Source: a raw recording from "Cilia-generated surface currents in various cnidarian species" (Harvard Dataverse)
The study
Live cnidarians of many groups (including corals, anemones, octocorals, hydrozoans and jellyfish) were filmed after adding fluorescent beads, to trace any water movement along the body surface. There are usually three specimens or colonies per species; no treatments or controls are recorded.

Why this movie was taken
It is one of three Anemonia viridis recordings in this species survey. A sea anemone is a solitary polyp with tentacles around an oral disc. A concentrated suspension of 63-75 µm beads was applied at an unrecorded time. This is magnified colour-camera video under red fluorescence lighting: beads are bright dots, clumps or clouds, or discs when out of focus; glow enlarges them. Cilia are not labelled and no tissue stain is recorded; tints depend on lighting. Orientation and pixel size are unknown, and the round black border is the edge of the optics. There are 368 frames, 0.1668 s apart (0.0 to 61.2 s); one frame in 5 was kept. Beads can also move by sinking, leftover flow or the animal's own movements, and can stick in mucus; whole-view shifts and focus or brightness changes can come from the camera or operator.

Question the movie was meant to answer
Do beads move along the animal's surface, and if so, where and in which direction?

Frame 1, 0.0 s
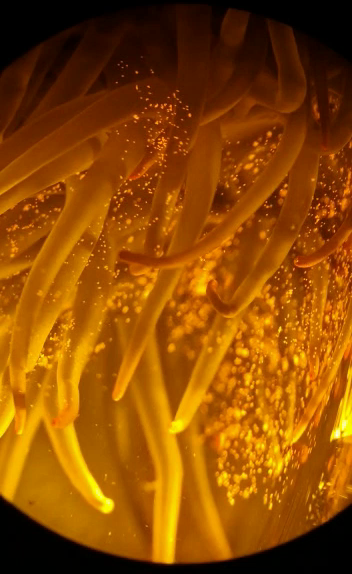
This *Anemonia viridis* polyp holds out a crown of long, hollow tentacles, each an extension of the gut cavity. Fluid pressure stiffens them against a thin body wall, where longitudinal muscle fibres shorten or bend the tentacle and circular fibres narrow and lengthen it. The outer epidermis carries stinging cells, adhesive spirocytes and mucus-secreting cells, and the inner gastrodermis normally houses photosynthetic algae. In other anemones, epidermal cilia beat in a coordinated direction, often toward the tentacle tips, moving mucus and particles and stirring the water layer through which gases and nutrients exchange. The beads test whether this animal's surface drives such transport, and in which direction.

At the start the tentacles are inflated and extended, smooth-sided and overlapping, with several tips hooked, so the polyp is open rather than contracted. Beads form a dense cloud among the tentacles on one side and a looser scatter elsewhere. Some overlie tentacle shafts, and small clumps near several tentacles may be held in mucus, though overlap in depth could look the same. One frame cannot show flow. Cilia-driven transport would appear as beads travelling along a tentacle relative to its own surface, whereas sinking or leftover flow would carry free beads together, regardless of tentacle orientation.

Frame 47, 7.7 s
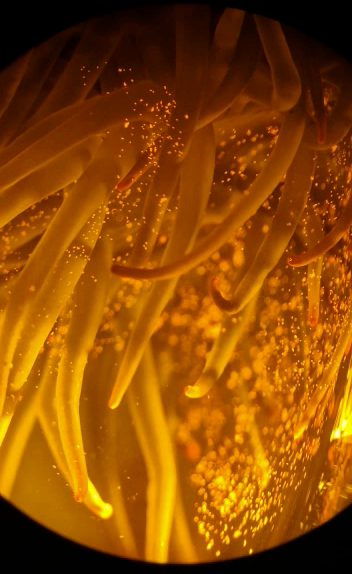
Neighbouring tentacles are moving independently: some shorten while another lengthens, so these are local muscle actions rather than a withdrawal of the whole polyp. Beside the bead cloud, one hooked tentacle draws its tip back toward its base, most strongly after about 4 s, and kinks just behind the tip. A nearby slender tentacle also shortens. Longitudinal muscle probably pulls both back, with more contraction on one side making the kink; contact with beads could be the trigger, but spontaneous movement is equally possible. On the opposite side, a hooked tentacle uncurls and extends, mostly in the first 4 s, as expected if longitudinal muscle relaxes and internal fluid refills it.

The free beads ride a dying current. The dense cloud streams across differently angled tentacles, fast at first and roughly four to five times slower by the end, while beads among other shafts move sideways or the opposite way and slow with it. That decay, and the mixed directions within one crown, fit water set moving before the recording, perhaps when the beads were added, rather than steady ciliary transport. Two beads apparently on the kinking tentacle's shaft keep nearly the same place on it, probably held in mucus. No clear travel along a surface is visible yet.

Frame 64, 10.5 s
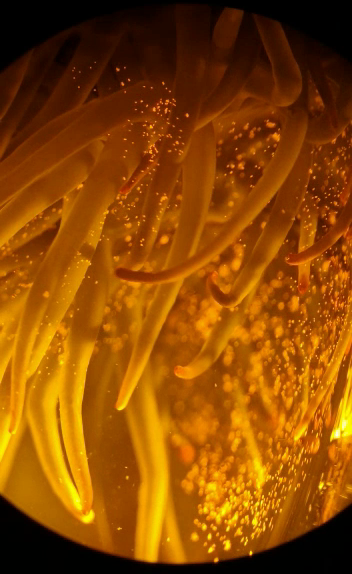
Neighbouring tentacles are still working independently, now bending sideways as well as shortening. Of two long tentacles lying side by side, the rear one steadily draws its tip in behind its neighbour's, while the front one's tip swings the other way and reaches slightly further. By 10 s a gap opens between their shafts even as the tips overlap, so each is curving rather than simply being pushed. Longitudinal muscle contracting on one side, against the pressurised fluid inside, would produce this bend. Near the bead cloud, the kinked tentacle and the slender one keep retracting, and the kink eases into a smoother curve, suggesting that contraction is now spread more evenly along the shaft.

Two beads near the front tentacle's tip shift along with it, and a bead patch over a still tentacle keeps its arrangement. Both fit beads held in mucus. The large cloud shifts only slightly, and no bead clearly travels along a surface, though slow ciliary transport could go unnoticed over 3 s.

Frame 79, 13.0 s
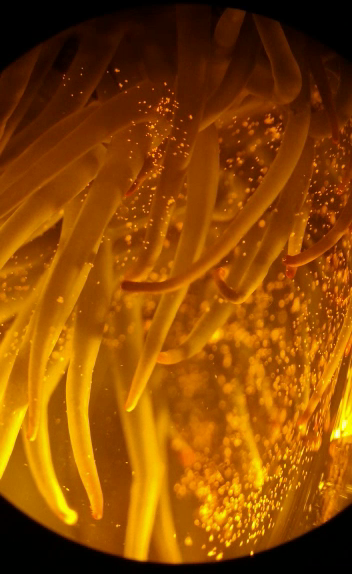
The tentacles keep bending, and several now share a component of motion. The tips of several foreground tentacles swing the same way, while the rear of the side-by-side pair, and a deeper, blurred shaft, move together the opposite way. The pair therefore uncrosses: their tips still overlap at first, separate by about 11.7 s, and stand well apart by 13 s. This makes purely independent bending too simple; a slight turn of the oral disc could add a shared sway. Fixed background features hold still, so a shift of the view is unlikely to contribute. Beside the cloud, the kinked tentacle is more clearly acting alone: it keeps shortening and draws its bent tip in close to a straighter shaft, probably by longitudinal muscle contraction.

A few beads in the open water between the tentacles hardly move while the shafts swing past, so a strong local current is unlikely to be pushing them. A clump on one foreground tentacle and beads near the front tentacle's tip travel with their shafts, keeping roughly the same positions on them. That fits mucus retention, with no visible ciliary transport.

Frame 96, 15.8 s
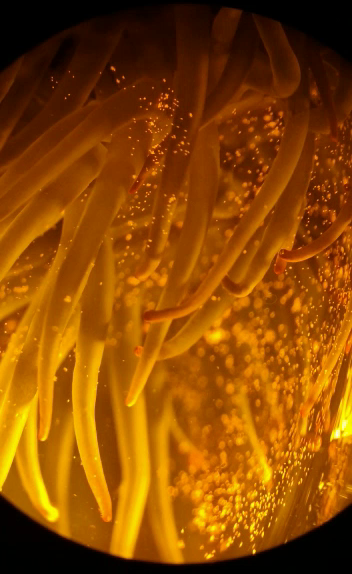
One long, curved tentacle beside the bead cloud makes the fastest movement so far. Its tip lies across a bead-speckled neighbour and hardly moves until 14.0 s, then jerks back within about a third of a second, uncovering the neighbour's bent tip, and by 14.8 s reaches partly out again along a lower path. A brief longitudinal-muscle twitch followed by partial refilling would explain this; so would release of a tip that had been sticking to its neighbour, perhaps through spirocytes. The neighbour is not visibly tugged, so contact is unproven. Nearby, the tentacle that kinked and shortened earlier now reaches out again: its tip emerges past a straight shaft by 14.8 s, having extended behind it.

Elsewhere the slow sway continues: foreground tips move opposite to deeper shafts while one straight tip between them stays nearly fixed. The background does not shift, so this fits a slight turn of the disc better than camera movement. A clump still rides with its foreground shaft, and specks in the gap barely move. At the cloud's outer margin, beads that had streamed past at the start now creep slowly back the other way, again as a group rather than along any one tentacle, so no ciliary transport is evident.

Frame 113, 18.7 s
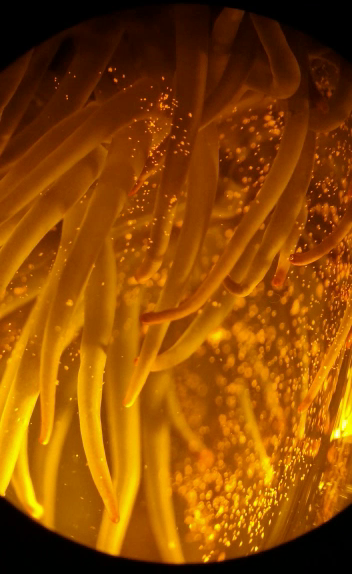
The tentacles at the animal's edge are the active ones now. A slender tentacle that had shortened since the start stops at about 15-16 s and begins to reach out again, its tip moving down from behind a short dark one, probably as its longitudinal muscle relaxes and internal fluid refills it. The short dark tentacle slides its tip slightly aside by about 18 s, so the two disengage; neither visibly tugs the other. Above them, a thin hanging tentacle makes brief pull-backs: it draws in at about 16.3 s, is out again by 17.3 s, then folds up after 17.8 s and stays drawn in at 18.7 s. By contrast, the long curved tentacle that jerked back earlier holds its tip almost still across the straight neighbour.

The slow sway continues: the large foreground tip now crosses a deeper shaft moving the other way. Specks and a small clump in the water beside it stay almost fixed, as does the background, so a shift of the whole view cannot explain this, though disc turning remains possible. Beads on the foreground shaft keep their distance from its moving tip, fitting mucus retention. No ciliary transport toward tip or base is evident.

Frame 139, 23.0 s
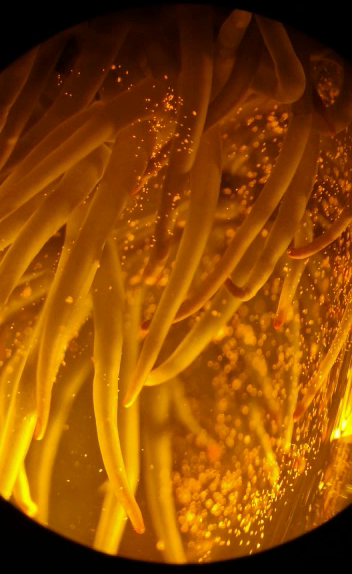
The curved tentacle beside the bead cloud repeats its fast pull-back and re-extension, this time changing path. Its tip lies across the front of a straight neighbour until about 19.7 s, has withdrawn to the near side by 20.2 s, then reaches out again behind that neighbour, emerging on its far side by about 22 s. Repetition without visible tugging favours a brief longitudinal-muscle twitch and partial refilling over release of a stuck tip. The hooked tentacle's tip, which had poked out behind the same neighbour, goes out of sight as its shaft swings downward. At the edge, the thin hanging tentacle that had folded up reaches out again by about 19.8 s.

The slender tentacle nearby, which shortened at the start, lengthens steadily throughout, its tip moving away from the shafts that overlap its base. This slow reach fits muscle relaxation with fluid refilling, though it could be partly uncurling from behind them.

The slow sway reaches a turning point: the deeper shafts, which had been swinging away from the cloud, stop at about 20-22 s. The large foreground tip keeps swinging toward the cloud, carrying its attached beads at much the same spacing, as mucus retention predicts. Nearby water specks drift slightly the same way, by much less, perhaps stirred by the swing or left-over flow. No bead clearly travels along a tentacle surface.

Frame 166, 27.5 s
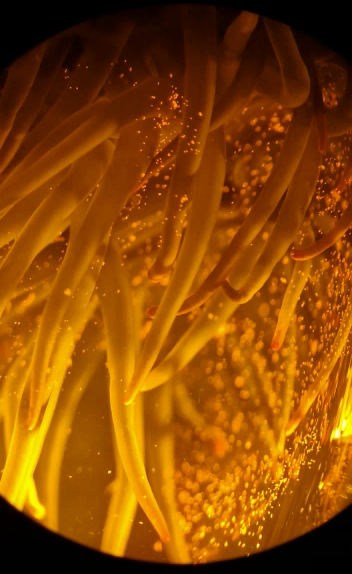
Two slender tentacles on the bead-cloud side keep lengthening. The nearer moves its tip away from its base in every frame, with no twitch, as expected if relaxing longitudinal muscle lets internal fluid push it out. This supports true extension over simple uncurling, since its visible shaft grows while staying nearly straight. By contrast, the curved tentacle only draws its tip up slightly and leaves it showing beyond the straight neighbour, so the fast pull-back does not recur here.

The deeper shafts have now reversed their sway and swing toward the cloud, in step with the largest foreground tentacle, while another foreground tentacle draws its tip away and slightly back, exposing more of the shaft behind it. A shared turn of the disc could carry the first group, but it would not easily produce the opposite swing, so local bending probably contributes.

Attached beads travel with the larger shaft. Nearby water specks drift a shorter distance the same way, consistent with entrained or leftover flow. No bead clearly moves along a tentacle surface.

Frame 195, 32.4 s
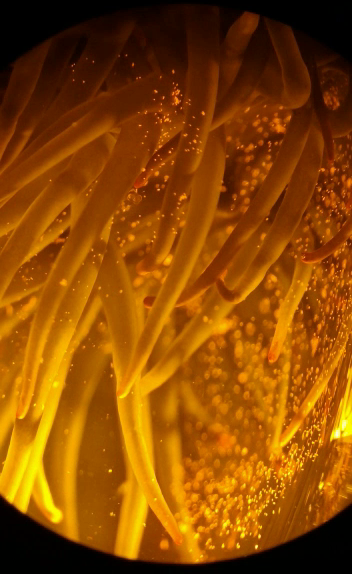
The two large foreground tentacles keep swinging apart: the larger carries its tip further toward the bead cloud, while the other draws its tip back and away, with local longitudinal-muscle bending still likely. The deeper shafts move with the larger one against a fixed background, so a shared sway from disc turning also remains likely. The two slender tentacles beside the cloud continue their slow extension, as refilling with internal fluid would predict.

Near the bead-speckled shafts, a dark-tipped tentacle that had held still pulls in at about 31.0 s, reaches out along a steeper path by 31.9 s and is back near its old line by 32.4 s. This resembles the curved tentacle's earlier twitch and partial refilling, suggesting that brief pull-backs are not confined to one tentacle.

Beads on the larger shaft ride with it at nearly constant spacing. Several specks in the gap beside it stay almost fixed for 5 s; they may sit in still water or have settled on a surface behind, making them weak flow tracers. No ciliary transport is evident.

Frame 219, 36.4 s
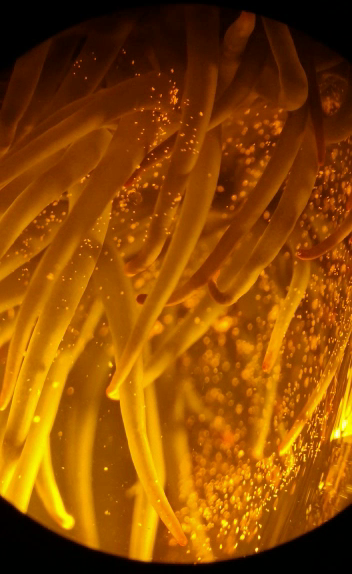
The polyp's larger tentacles keep up a slow sway without any fast twitch among them: near tentacles, including the curved one, carry their tips away from the bead cloud while deeper shafts still swing toward it. The background stays fixed, so this shearing between layers is real movement, fitting a slight turn of the oral disc. Local bending still seems to contribute, because the larger foreground tentacle now has an almost still tip while its partner's tip slides clear past its edge. A group of shafts farther from the cloud also spreads apart, uncovering a beaded one behind.

The two slender tentacles beside the cloud extend a little further, as refilling would predict, and a blurred one behind them swings aside into view.

Beads on the large shaft keep their spacing, fitting mucus retention. In the gap beside it, most specks creep opposite to the flanking shafts, but one out-of-focus bead creeps with them. That argues against one uniform current and fits water sheared between differently moving shafts. No bead clearly travels along a tentacle.

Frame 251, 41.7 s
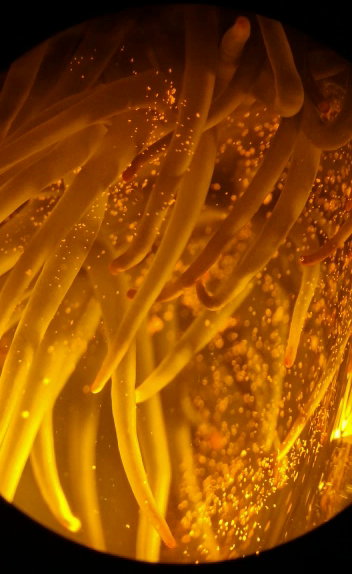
Brief pull-backs return and now involve more tentacles. At the animal's edge beside the bead cloud, a dark-tipped tentacle draws back by 38.2 s and has largely reached out again by 39.9 s. In the same second a thin neighbour lifts its hanging tip and stays folded back. The tentacle near the bead-speckled shafts extends slowly, retracts by 40.9 s, then re-extends, repeating its earlier pull-back. Longitudinal-muscle twitches with partial refilling fit these cycles. The near-simultaneous pair could share a trigger through the nerve net, but may be coincidence. The slender tentacle that had been lengthening now mainly swings sideways.

The shared sway turns again. The deeper shafts stop swinging toward the cloud at about 38-40 s and then move away from it together with the foreground shafts, about 18 s after their previous turn. The hooked tentacle's tip slides behind the largest shaft and emerges on its cloud side. In the gap, sharp specks creep with the foreground and a blurred bead creeps the opposite way, so no single current moves them all. Beads ride with their shafts, and no ciliary transport is evident.

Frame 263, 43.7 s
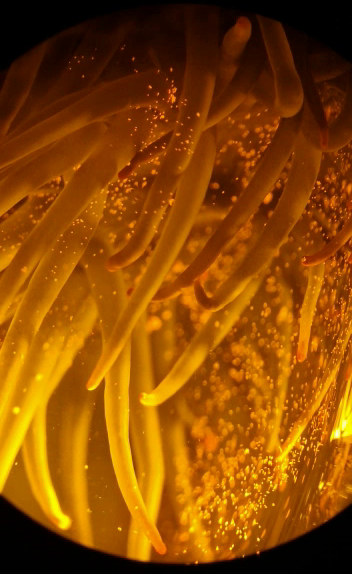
Another edge tentacle now refills after folding back. Its thin, dark-tipped end, probably the neighbour that lifted earlier, reaches down quickly until about 42.7 s, then slows. That deceleration fits relaxing longitudinal muscle letting internal fluid push the tip out. The tentacle among the bead-speckled shafts seems to repeat its short cycle, pulling in at about 42.3 s and reaching out again by 43.0 s. The slender tentacle beside the cloud still swings sideways.

The foreground shafts and the blurred ones behind them now sway together away from the cloud, while the hooked tip, probably the tentacle that kinked and shortened at the start, slides clear of the largest shaft. Foreground and deeper layers moving as one fits a shared turn of the disc. Specks in the gap shift about as far as the shafts beside them, perhaps in water carried by the sway. At the cloud's near margin, blurred beads also start to creep toward the side from which the tentacles arise, faster than beads farther out; since they fill the water beside a blurred shaft, this looks like a local current. Beads on the shafts ride with them, with no visible ciliary transport.

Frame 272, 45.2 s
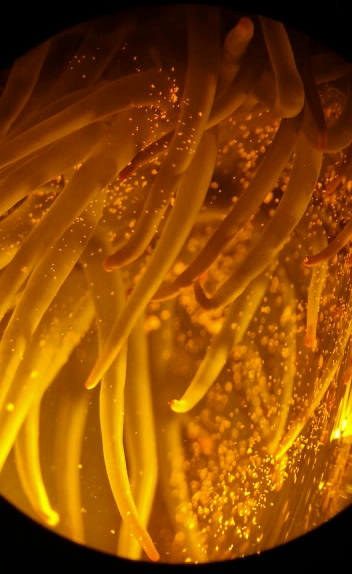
The hooked tentacle that recently slid clear of the largest foreground shaft now makes its own quick bend. It creeps toward the bead cloud until about 44.4 s, then sweeps its tip that way most rapidly until 45.0 s and slows. Its shaft steepens and shortens slightly while the hook at the tip tightens. Longitudinal muscle contracting more strongly on one side would produce this curl. Blurred cloud beads next to it creep slowly the other way and the large foreground shafts also move the opposite way, so a passing current does not explain it.

At the edge, the slender tentacle that had been lengthening since about 16 s now draws its tip back slowly and swings aside, so its long extension has ended.

The foreground shafts still sway away from the cloud, and specks in the gap move about as far, again fitting entrained water. Beads on the large shaft travel with it, and none clearly moves along its surface.

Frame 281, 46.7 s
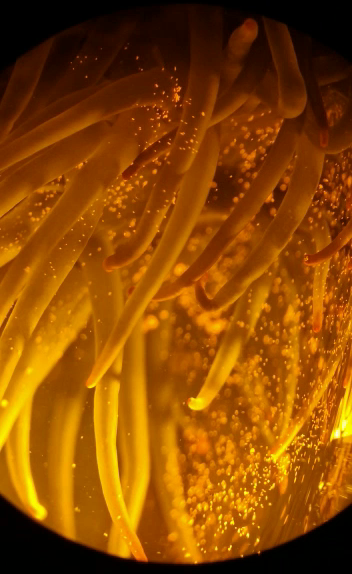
The hooked tentacle is finishing its bend toward the bead cloud rather than twitching back. It covers most of the distance by 46.0 s, then slows with its hook still tight, which fits longitudinal muscle on one side holding its contraction. At the edge, the slender tentacle keeps shortening, its tip drawing up steadily throughout. This slow withdrawal, without refilling, contrasts with the earlier fast cycles.

The large foreground shafts keep swaying away from the cloud, but the bead-speckled tentacles farther up shift slightly the opposite way. This fits a tilt or turn of part of the oral disc better than one current pushing the whole crown, though local bending clearly adds to it. A dark notch on the largest shaft, beside its neighbour's nearly still tip, may be a shadow or a shallow crease.

The cloud is splitting: its outer beads hardly move, while blurred beads along its near margin drift steadily toward the tentacle bases. They move beside and across a blurred shaft that itself swings sideways, so the drift could be water rising past it. Specks in the gap again move about as far as the shafts, while beads on the largest shaft travel with it. No ciliary transport is established.

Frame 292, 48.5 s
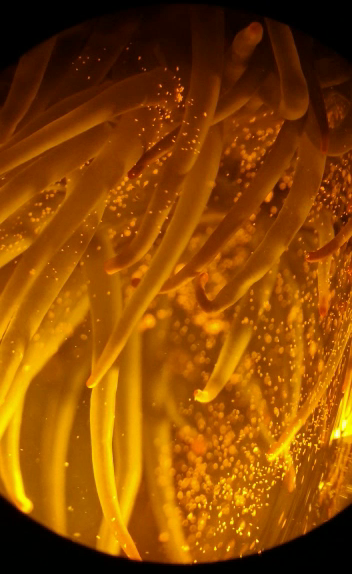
The slender edge tentacle is still shortening beside the bead cloud, drawing its tip steadily toward its base with no refilling, so its longitudinal muscle is probably holding a slow contraction. Farther up, the thin hanging tentacle makes a brief twitch: its tip pulls in at about 47.0 s, is back out by about 47.5 s, then reaches slightly further. The hooked tentacle creeps only a little farther toward the cloud, its hook still tight, and its tip begins to draw back.

The lower shafts keep swaying away from the cloud, most at the outer tip, while the upper bead-speckled tentacles shift the other way. The foreground tip between them stays nearly still. This pivot-like pattern further supports a tilt or turn of part of the disc. The notch on the largest shaft fades by about 47.7 s as the shaft slides beneath its neighbour, favouring a shadow over a crease.

Specks in the gap drift with the nearby shafts, and attached beads ride along. Blurred beads along the cloud's near margin keep moving toward the tentacle bases, several times faster than the outer cloud. The stream is wider than the blurred shaft it passes, so it is not shown to be surface transport.

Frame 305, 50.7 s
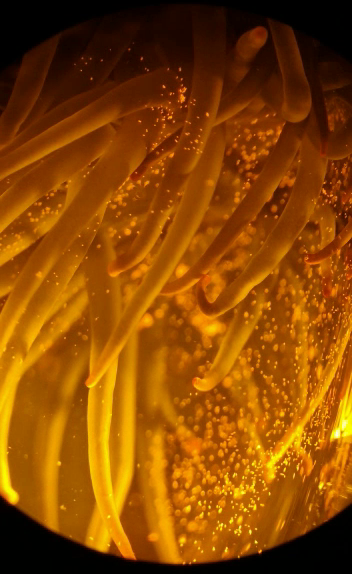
The hooked tentacle has stopped bending toward the bead cloud and now shortens: its tip draws back toward its base at a steady rate with the hook still curled. Longitudinal muscle contracting on both sides of the shaft, rather than one, would shift bending into withdrawal. At the edge, the slender dark-tipped tentacle also shortens steadily without refilling, while lower down a bead-lined slender one lowers its tip as another tip behind it pulls up and aside. Extension and contraction thus still coexist in neighbours.

The lower shafts keep swaying away from the cloud, the outer tip furthest, while upper tentacles drift the other way around the nearly still foreground tip, again fitting a partial disc tilt. Specks in the gap move with the shafts, but one uncovered on the cloud side of a swaying shaft stays fixed, so any entrained water is local. The blurred beads along the cloud's margin continue toward the tentacle bases, fastest near the blurred shaft and slower with distance from it. Water dragged along by that tentacle's surface would give this pattern, but so would leftover flow or beads at different depths. Beads on the largest shaft keep their places, with no visible ciliary transport.

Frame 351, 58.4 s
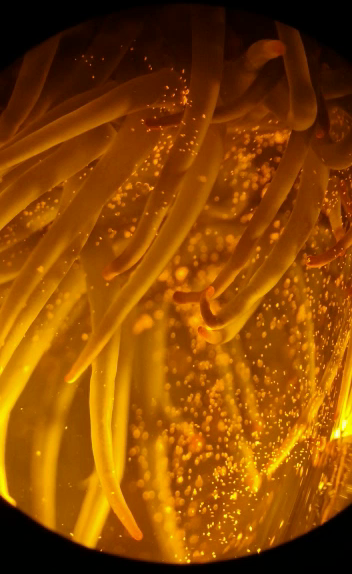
More tentacles are now shortening than lengthening, although each does so locally. The hooked tentacle withdraws its tip in every frame until it lies behind its curved neighbour, so sustained longitudinal-muscle contraction probably drives this, and the slender edge tentacle is drawn up out of clear view. The dark-tipped tentacle among the bead-speckled shafts twitches again: it pulls in at about 52.1 s, partly refills by about 54.5 s, then swings to a new, more sideways path by 58.0 s. The long curved tentacle that twitched early in the movie holds its length until about 57.5 s, then draws its tip back quickly.

The lower foreground tentacle also draws up its tip. The lower shafts slow and end their swing away from the cloud, most of them at about 53-55 s, roughly 15 s after their last turn, and the foreground tip then bends toward the cloud. The formerly still tip above it swings the other way, so local bending adds to the shared sway.

A broad band of blurred beads keeps drifting toward the tentacle bases beside a blurred shaft, at a small angle to it. The beads nearest the shaft move several times faster than the outer cloud, but the band extends well beyond the shaft on the cloud side, so leftover or stirred flow remains as likely as drag from a ciliated surface. Beads on the sharply focused foreground shaft do not join this drift.

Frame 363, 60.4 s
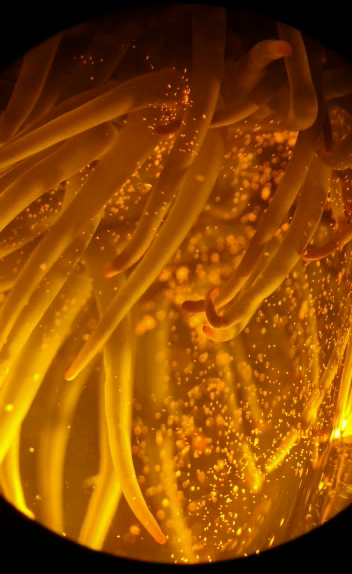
The lower shafts now swing back toward the bead cloud. The foreground tentacle leads with a steady sweep that is greatest at its tip, and it no longer shortens. Blurred shafts behind it, and one near the edge, move the same way, while the tip above stays almost still again. This brings back the pivot-like pattern in reverse, so a partial disc tilt probably still contributes.

Local contractions continue. The dark-tipped tentacle among the bead-speckled shafts pulls in by 58.7 s and stays in, unlike its earlier cycles, as if its longitudinal muscle holds the contraction. Near the hooked group, a dark tip draws back slightly after 59.4 s.

In the gap, a blurred bead drifts steadily against the swinging shafts while sharper specks barely move, so the water there is not simply carried along. At the cloud's margin, blurred beads still drift toward the tentacle bases, now somewhat more slowly. Beads on the foreground shaft ride with it at constant spacing, and no ciliary transport is visible.

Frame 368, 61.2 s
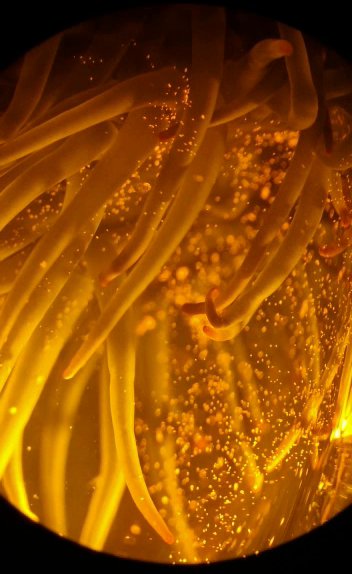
Fast local muscle action continues to the end, on top of the slow sway. At the edge beside the bead cloud, a dark-tipped tentacle holds its place until about 60.7 s, draws back quickly by 61.0 s, then nearly stops, consistent with a brief longitudinal-muscle contraction not yet followed by refilling. Among the upper shafts, another tip pushes out by about 60.7 s and then holds, probably as its muscle relaxes. The small dark tip beside the bead-speckled shafts remains drawn in.

The lower foreground tentacle keeps sweeping toward the cloud, with the deeper shafts beside it, while the tip above shifts only slightly the other way. This still fits partial disc tilt plus local bending. In the gap, the blurred bead creeps against the sweep and a sharper speck creeps with it, and beads at the cloud's margin still drift toward the tentacle bases, so no uniform current explains them all. Beads ride with their shafts to the end: this minute shows probable mucus retention and tentacle movement, but no ciliary transport that can be told apart from water flow, though slow transport could be missed.

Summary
This *Anemonia viridis* polyp moves each tentacle as a fluid-filled tube. Longitudinal muscle probably shortens or bends it, and relaxation lets gut fluid push it out again. The crown stays open throughout, but neighbouring tentacles act separately. The curved tentacle beside the bead cloud pulls back quickly at about 14.0 and 20 s, reaching out again each time, and draws in once more at about 57.5 s. Similar brief pull-backs occur in a thin edge tentacle (from about 16 s) and in a dark-tipped one among the bead-speckled shafts (31, 41, 42 and 52 s). Two neighbours cycle slowly: the hooked tentacle shortens until about 13 s, reaches out, bends at 44–46 s and withdraws from about 48 to 58 s, and a slender one shortens until about 15 s, lengthens to about 42 s and shortens again by 53 s.

A slow sway runs beneath these actions. The lower shafts swing back and forth together against a fixed background, turning at about 20–22, 38–40 and mostly 53–55 s. Partial turning or tilting of the oral disc plus local bending could produce it; camera movement does not. Some beads ride with their tentacles, probably held in mucus.

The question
Partly. Beads move, but none clearly travels along the animal's surface, so no direction of surface transport can be given. On the sharply focused foreground shaft, beads keep nearly constant spacing as it swings (10.5–23.0, 32.4–50.7 and 50.9–61.2 s), which fits mucus retention. Free beads show two main flows. First, the cloud streams across the tentacles and slows about fivefold within 8 s, as leftover flow would. Second, from about 42 s to the end, a broad band of blurred beads at the cloud's margin drifts toward the tentacle bases beside a blurred shaft, several times faster near it than in the outer cloud. This is the nearest thing to directed transport here, but the band is wider than the shaft and its depth is unknown, so leftover flow, water stirred by the sway and surface-driven flow cannot be separated. Slow ciliary transport, or transport in a thin layer too small for these large beads to sample, could have been missed.

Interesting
First, slow rhythm: the hooked and slender tentacles shorten, lengthen and shorten again over about 35–45 s, and the shared sway takes about 34 s from one turn to the next of the same kind. A slow pacemaker acting through the nerve net could link them, or the match could be chance, since under two cycles were recorded. Confidence in the timing is good, in a common cause low. Longer filming before and after bead addition, with recordings of nerve-net activity, would test it.

Second, the baseward bead drift beside the blurred shaft (42–61 s) is fastest near the tentacle. Drag from cilia, a current rising past it, or different depths could explain this. Confidence in the drift is high, in a ciliary cause low. Focusing on that shaft, with smaller beads and with cilia arrested, would separate these.

Third, fast pull-back and re-extension recur in certain tentacles, once in two edge tentacles within the same second (38 s). They could be spontaneous or responses to bead contact. I am confident of the repetition but not the cause. Comparing bead pulses with bead-free water pulses would test contact.

